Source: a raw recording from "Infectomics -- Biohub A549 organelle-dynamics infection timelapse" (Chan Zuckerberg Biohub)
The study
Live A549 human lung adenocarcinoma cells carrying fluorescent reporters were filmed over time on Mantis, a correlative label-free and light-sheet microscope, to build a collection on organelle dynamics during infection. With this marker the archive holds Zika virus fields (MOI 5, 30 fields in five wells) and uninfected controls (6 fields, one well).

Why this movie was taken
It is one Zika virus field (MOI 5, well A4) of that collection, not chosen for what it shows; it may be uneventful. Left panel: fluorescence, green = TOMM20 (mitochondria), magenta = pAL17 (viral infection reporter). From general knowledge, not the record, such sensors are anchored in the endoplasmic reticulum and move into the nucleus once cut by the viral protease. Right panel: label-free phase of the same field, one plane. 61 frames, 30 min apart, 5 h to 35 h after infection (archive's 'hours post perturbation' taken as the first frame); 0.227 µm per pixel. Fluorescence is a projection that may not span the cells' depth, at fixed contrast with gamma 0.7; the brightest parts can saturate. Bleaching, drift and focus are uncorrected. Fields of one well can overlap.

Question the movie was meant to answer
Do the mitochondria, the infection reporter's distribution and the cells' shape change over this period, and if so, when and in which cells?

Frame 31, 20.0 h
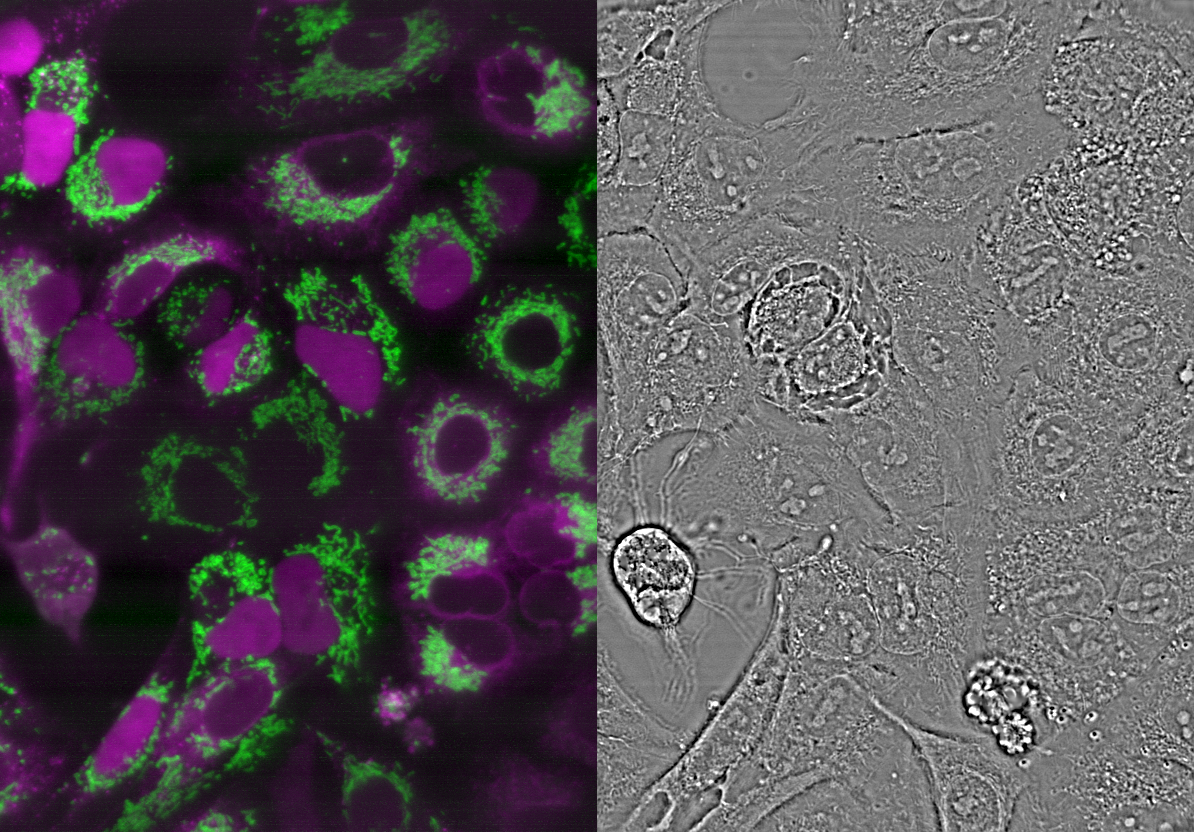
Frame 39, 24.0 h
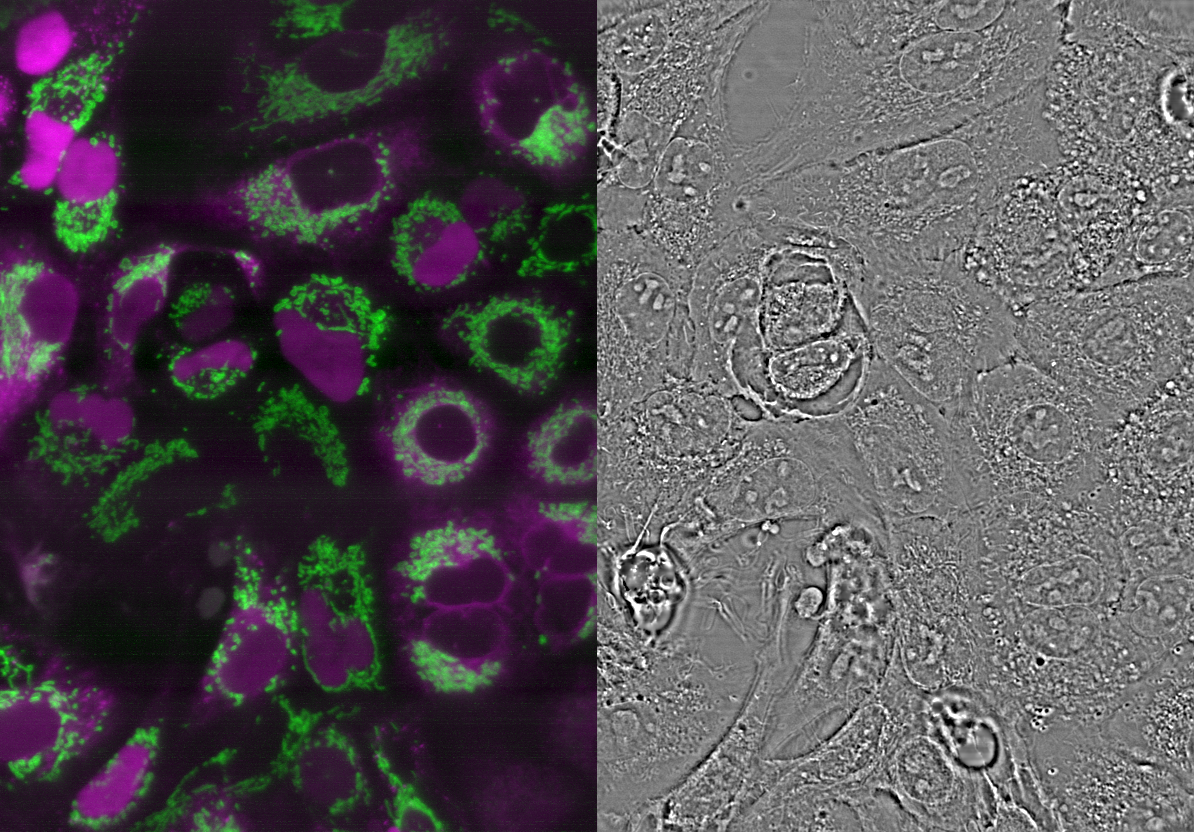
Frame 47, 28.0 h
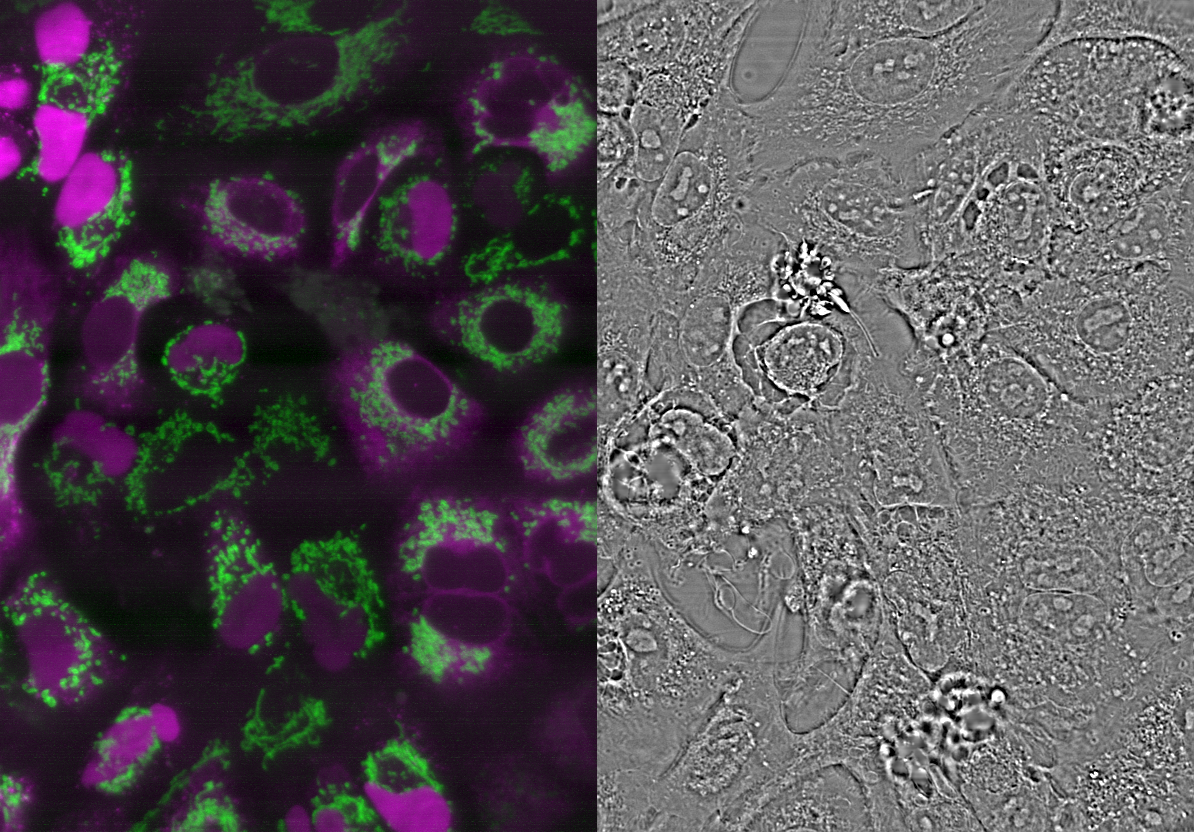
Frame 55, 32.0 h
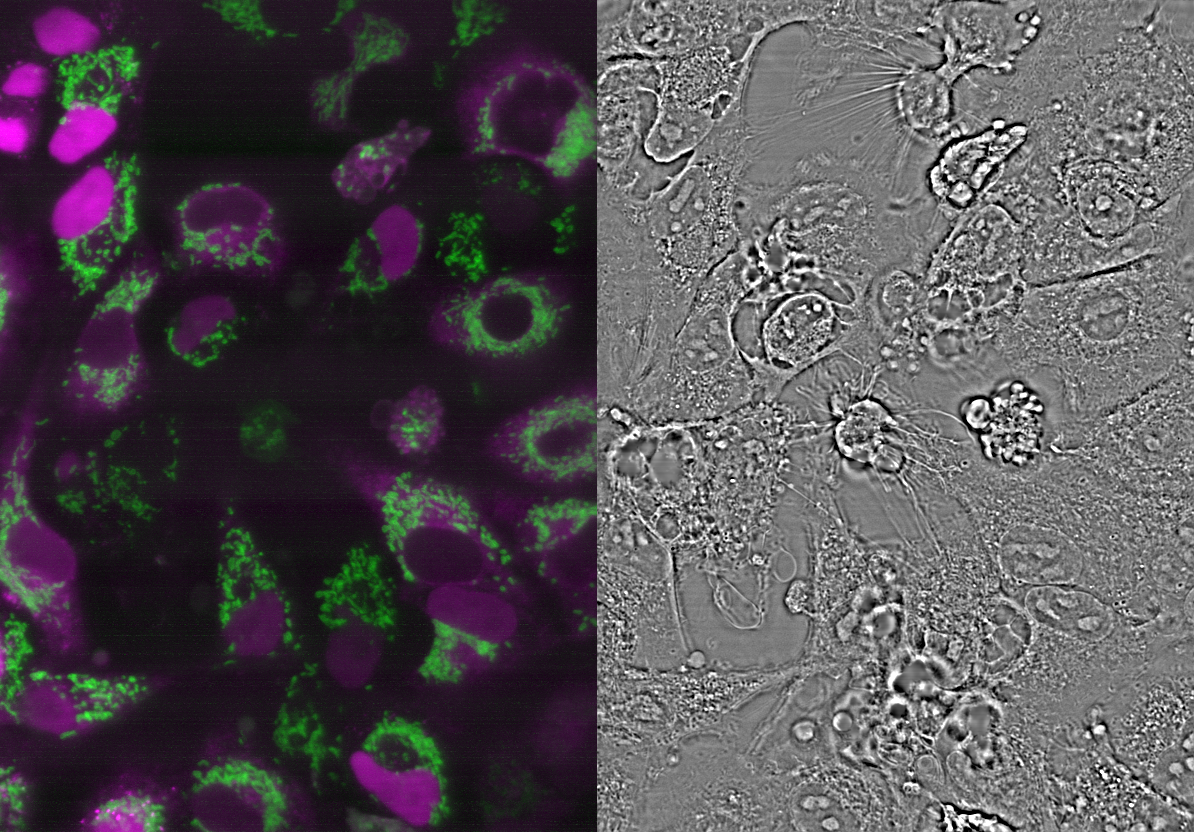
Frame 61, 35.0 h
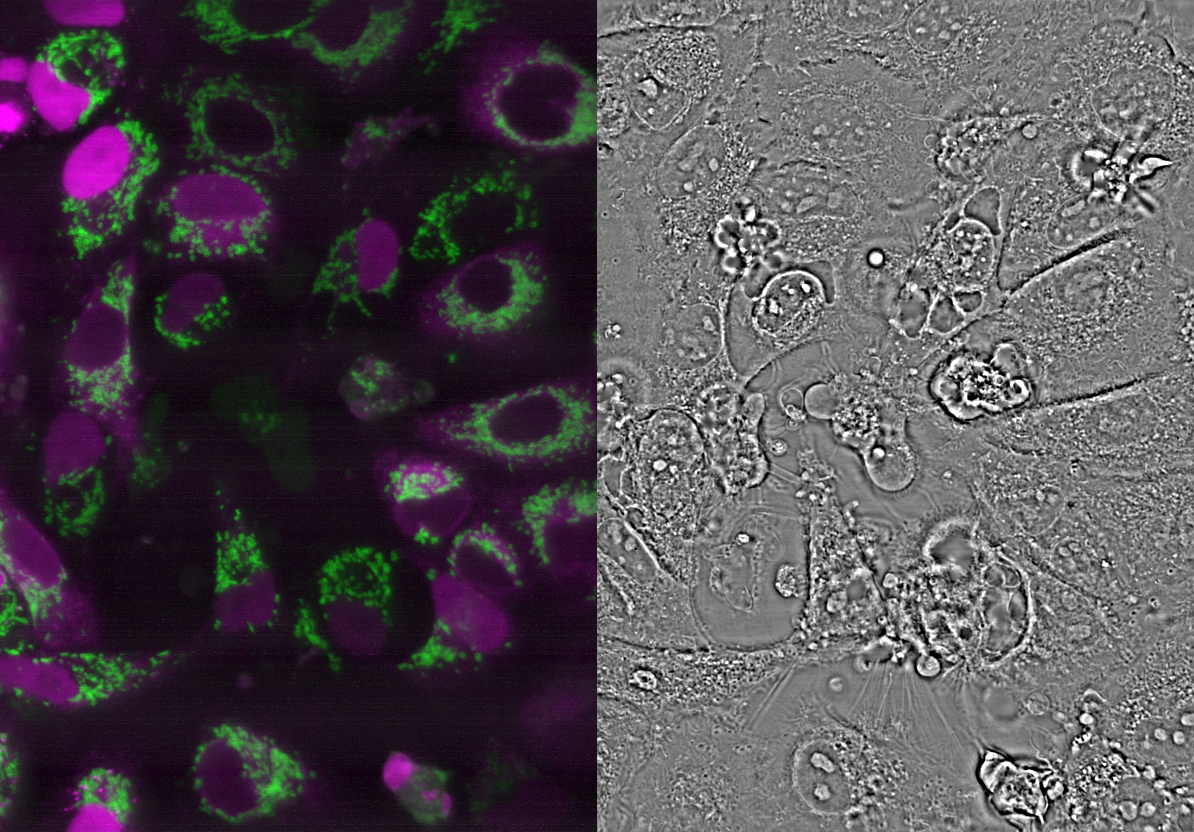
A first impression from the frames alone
A reporter-positive epithelial cell may engulf the first apoptotic corpse, then dies itself. Seen: the shrunken corpse lies below the notched-nucleus cell at 24-25.5 h and abuts it by 27 h. From 28 h, phase shows one rounded, vacuolated outline at that place holding one or more lucent round bodies. At about 29-30.5 h the neighbour's TOMM20 mitochondria ring a dark round hole beside its nucleus, at the same place as the phase vacuole. By 31.5-32 h its nuclear pAL17 has shrunk and faded, and debris is there by 34 h. Known: epithelial cells can take up apoptotic bodies. Inference: this is efferocytosis by a probably infected cell, and the ingested body may help indent its nucleus. My notes had put the notch down to ER remodelling, but it was visible by about 23 h, so uptake could only deepen it. Overlap in projection could mimic uptake.

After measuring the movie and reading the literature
Dead cell passes its neighbour, probably not swallowed
In one encounter, a shrunken dead cell overlaps a Zika-reporter-positive neighbour for about four hours and moves off; the neighbour's dented nucleus and ring of mitochondria were there before the overlap, and what is probably the same cell is still there at the end.

The test that would settle this, a z-stack showing whether a membrane encloses the corpse, is not available. Everything below concerns one encounter between two cells.

At the left edge of this Zika field a cell dies and shrinks to a vacuolated corpse. Above it sits a neighbour whose nucleus is filled with the infection reporter. The first reader proposed that the neighbour swallowed the corpse, that this may have dented its nucleus, and that it then died.

The meeting is real. The corpse touches the neighbour at 27 h, and at 28-31 h its lucent body lies about 2-4 µm from the centre of a mitochondrial ring beside the nucleus. The panels are aligned within 3 pixels. The segmented reporter-filled nucleus shrinks from 136 to 20 µm² by 32.5 h.

The order of events argues against swallowing. The notch and, by eye, the ring with reporter spots in its core are visible from 23-24 h, with the corpse outside. The notch is deepest, 3.0 µm, at 26 h and is 1.1-1.3 µm during overlap. Mitochondria cover 18-40% of the centre of the lucent body in projection.

Some measurements point the other way. The radial profile shows the early ring at 25 and 27 h but hardly at 24 or 26 h. The ring's core darkened as the corpse arrived at 28 h, and at 30 h mitochondria were sparser over the body than around it. The notch deepened while the corpse approached, and its later shallowing was measured on a partly hidden nucleus.

The ending also differs from the claim. From 31.5 h the lucent bodies shift away. At 33-35 h a reporter-filled nucleus of 159-178 µm² (91 at 33.5 h) is there with a mitochondrial ring. The 34 h debris is the reporter-poor cell on the right. That the surviving cell is the same neighbour is inferred, about 85%, because the nucleus jumps 10 µm between 32.5 and 33 h.

The projection can produce the appearance of uptake: fluorescence is flattened, phase is one plane, and a corpse above or below would look the same. A nucleus leaving the projected depth could also look like fading.

The likely cause of ring and dent is Zika's gathering of endoplasmic reticulum beside the nucleus, known from print but not tested here. One B2 cell and one B4 cell show similar compartments without a corpse inside; the one control has milder gaps. Dead-cell uptake by lung cells, scored by a crescent nucleus, is also known.

Verdict: real encounter; engulfment and death unsupported; temporary wrapping remains possible at about one in ten.

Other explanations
Engulfment question (with the 86% above, these add to 100%):
(A) Completed engulfment: about 4%. For: xy coincidence at 28-31 h, common rounded outline, darker ring core at 28 h. Against: earlier ring, departure of the lucent body, ring still present at 35 h.
(B) Partial or temporary wrapping, then release: about 10%. For: corpse and cell keep together for about 4 h in one outline. Against: no enclosing membrane shown; notch gets shallower. Only a z-stack would decide.
Separate questions:
(C) The neighbour died and another cell took its place at 33 h: about 15%. For: abrupt 10 µm jump, larger nucleus at 35 h. Against: two-lobed nucleus and mitochondrial ring followed through 32-33.5 h.
(D) Ring and notch are an ordinary Golgi/centrosome region, not viral: about 25%. For: milder gaps in the control. Against: reporter-filled nucleus, pAL17 spots in the core, strong form in B2.
(E) Misregistered panels: under 1%.

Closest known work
Nearest for the claim: PMC6695441 (opened, passages): dead-cell uptake by 21 normal-tissue cell lines including lung BEAS-2B, scored by a round ingested cell and a crescent nucleus compressed by it. Same: the claimed phenomenon. Differs: here the dent precedes contact and no enclosure is shown.
Nearest for my explanation: PMC10754076 (opened, passages): live imaging of Zika concentrating ER into a perinuclear compartment of 50-300 µm². Differs: ER marker; passages read show no mitochondrial ring or corpse.
PMC13517270 (opened, passages): Zika replication compartment is a toroidal ER structure next to the nucleus; other cell lines.
PMC10837083 (opened, passages): epithelial efferocytosis of Salmonella-infected neighbours; cites lung epithelial efferocytosis.
PMC9640912 (abstract only): protease-cleaved ER reporter for dengue.
Left as new: nothing that I would claim.

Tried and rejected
Automatic nucleus tracking jumped to a bright left-edge cell after 32 h; replaced by hand-seeded masks. Automatic ring centres before 26.5 h and at 27.5 h (12.1 µm) jumped to gaps between cells and are not used; the 31.5 and 32 h values (12.9 and 5.7 µm) are also unreliable or reflect separation. Hand-placed ring centres were used for radial profiles, so these are not blind. One B2 notch value (frame 54) failed and is discarded. The corpse outline was not segmented. Not run: z-stack, membrane or lysosome marker (not available); systematic counts of rings or overlaps across movies.

